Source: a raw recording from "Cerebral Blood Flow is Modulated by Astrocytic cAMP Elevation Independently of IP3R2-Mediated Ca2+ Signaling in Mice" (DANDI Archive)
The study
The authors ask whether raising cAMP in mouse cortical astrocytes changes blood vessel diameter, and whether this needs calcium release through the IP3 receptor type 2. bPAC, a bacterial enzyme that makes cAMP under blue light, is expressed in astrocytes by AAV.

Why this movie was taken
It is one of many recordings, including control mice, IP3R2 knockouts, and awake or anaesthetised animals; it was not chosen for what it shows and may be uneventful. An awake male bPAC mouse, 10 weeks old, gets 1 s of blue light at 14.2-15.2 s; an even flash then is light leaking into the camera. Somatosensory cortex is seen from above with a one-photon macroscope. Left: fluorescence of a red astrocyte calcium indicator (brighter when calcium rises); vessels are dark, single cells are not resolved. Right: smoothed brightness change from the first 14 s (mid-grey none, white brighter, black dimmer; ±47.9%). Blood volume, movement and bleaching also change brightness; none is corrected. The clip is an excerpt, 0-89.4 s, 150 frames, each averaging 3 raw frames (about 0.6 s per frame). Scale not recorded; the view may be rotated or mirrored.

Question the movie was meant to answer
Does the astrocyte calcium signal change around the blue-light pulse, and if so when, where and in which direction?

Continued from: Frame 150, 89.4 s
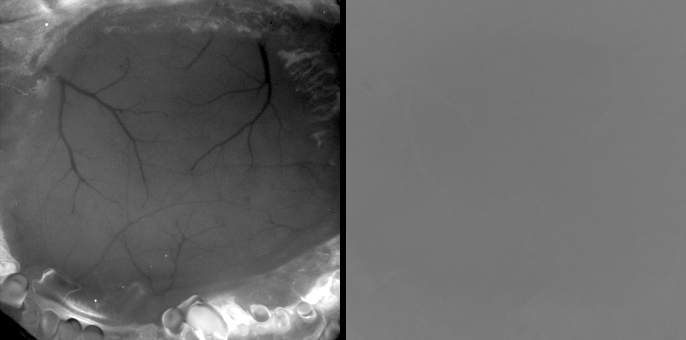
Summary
Cortical astrocytes form a continuous network around neurons and vessels, and their pooled calcium was quiet, within 1% of baseline, for the first 14 s. The light pulse should have switched on bPAC, which makes cAMP, though cAMP was not measured. Light leak hid the response at 14.4 s and contaminated 15.0 s. Astrocyte calcium then very probably rose across the whole exposed cortex, to about 45% above baseline centrally and 51% at the lower left at 16.2 s, with no travelling front. Central cortex fell to 17% by 19.2 s, paused with a bump near 21.6 s, then fell more slowly to about 4% by 37.8 s, probably as pumps and transporters outpaced release and entry. Smaller cortex-wide rises came without light, peaking near 10% at 33.6 s, 13% at 40.8 s and 7% at 61.2 s, each over within about five seconds. The signal then sagged to about 4% below baseline, half of it shared by the rim and probably bleaching or lamp drift. The pial vessels showed no clear change in width, but their contrast rose about a second after calcium, a hint of added blood.

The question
Yes: the astrocyte calcium signal rises after the pulse. The rise is upward and cortex-wide, strongest over central and lower-left cortex and weakest toward the upper right. It is clearest at 15.6 s, when the leaked light has gone from the rim but the cortex is brighter still. It peaks at 16.2 s, is about 12% at 22.8 s, and is near baseline by 46.8 s. Exact onset is hidden by the flash. The movie answers when, where and which direction clearly, but cause only partly. A control mouse given a 1 s pulse rose by no more than 1-2% after its leak ended, against startle or a direct light effect, though its leak was under half as strong and its baseline swung by 10%. The same bPAC mouse under anaesthesia, given 3 s of light, was still about 30% up after the pulse, also against startle. A direct light effect on the indicator is not excluded, and IP3R2 dependence is untested.

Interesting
1. Astrocytes made further synchronous rises near 34, 41 and 61 s without light, yet none in the 14 s before it. Arousal-driven noradrenaline, perhaps acting on cells sensitised by cAMP, could explain them; in the anaesthetised recording of the same mouse the decay was smooth. I am fairly sure of the rises, unsure of the cause. Pupil and movement recording, adrenergic blockers and light-free trials would test this.

2. The decay was fast until about 19 s, then slow, with a bump at 21.6 s. In neurons, bPAC-driven cAMP signals halve in about 10 s (PMC8522238), so calcium may fall while cAMP remains high, and release or entry would be transient. The two phases and the bump are clear; their cause is not. Imaging a cAMP sensor alongside calcium, and inhibiting PKA or phosphodiesterases, would test this.

3. The lower-left cortex rose more and stayed raised longer. Regional bPAC or indicator expression, or responsiveness, could differ, but uneven blue light is equally likely for the first rise. The later unprompted rises were also largest on the left, which favours expression or responsiveness. Mapping light intensity, comparing repeated trials and measuring expression in tissue sections would separate these.

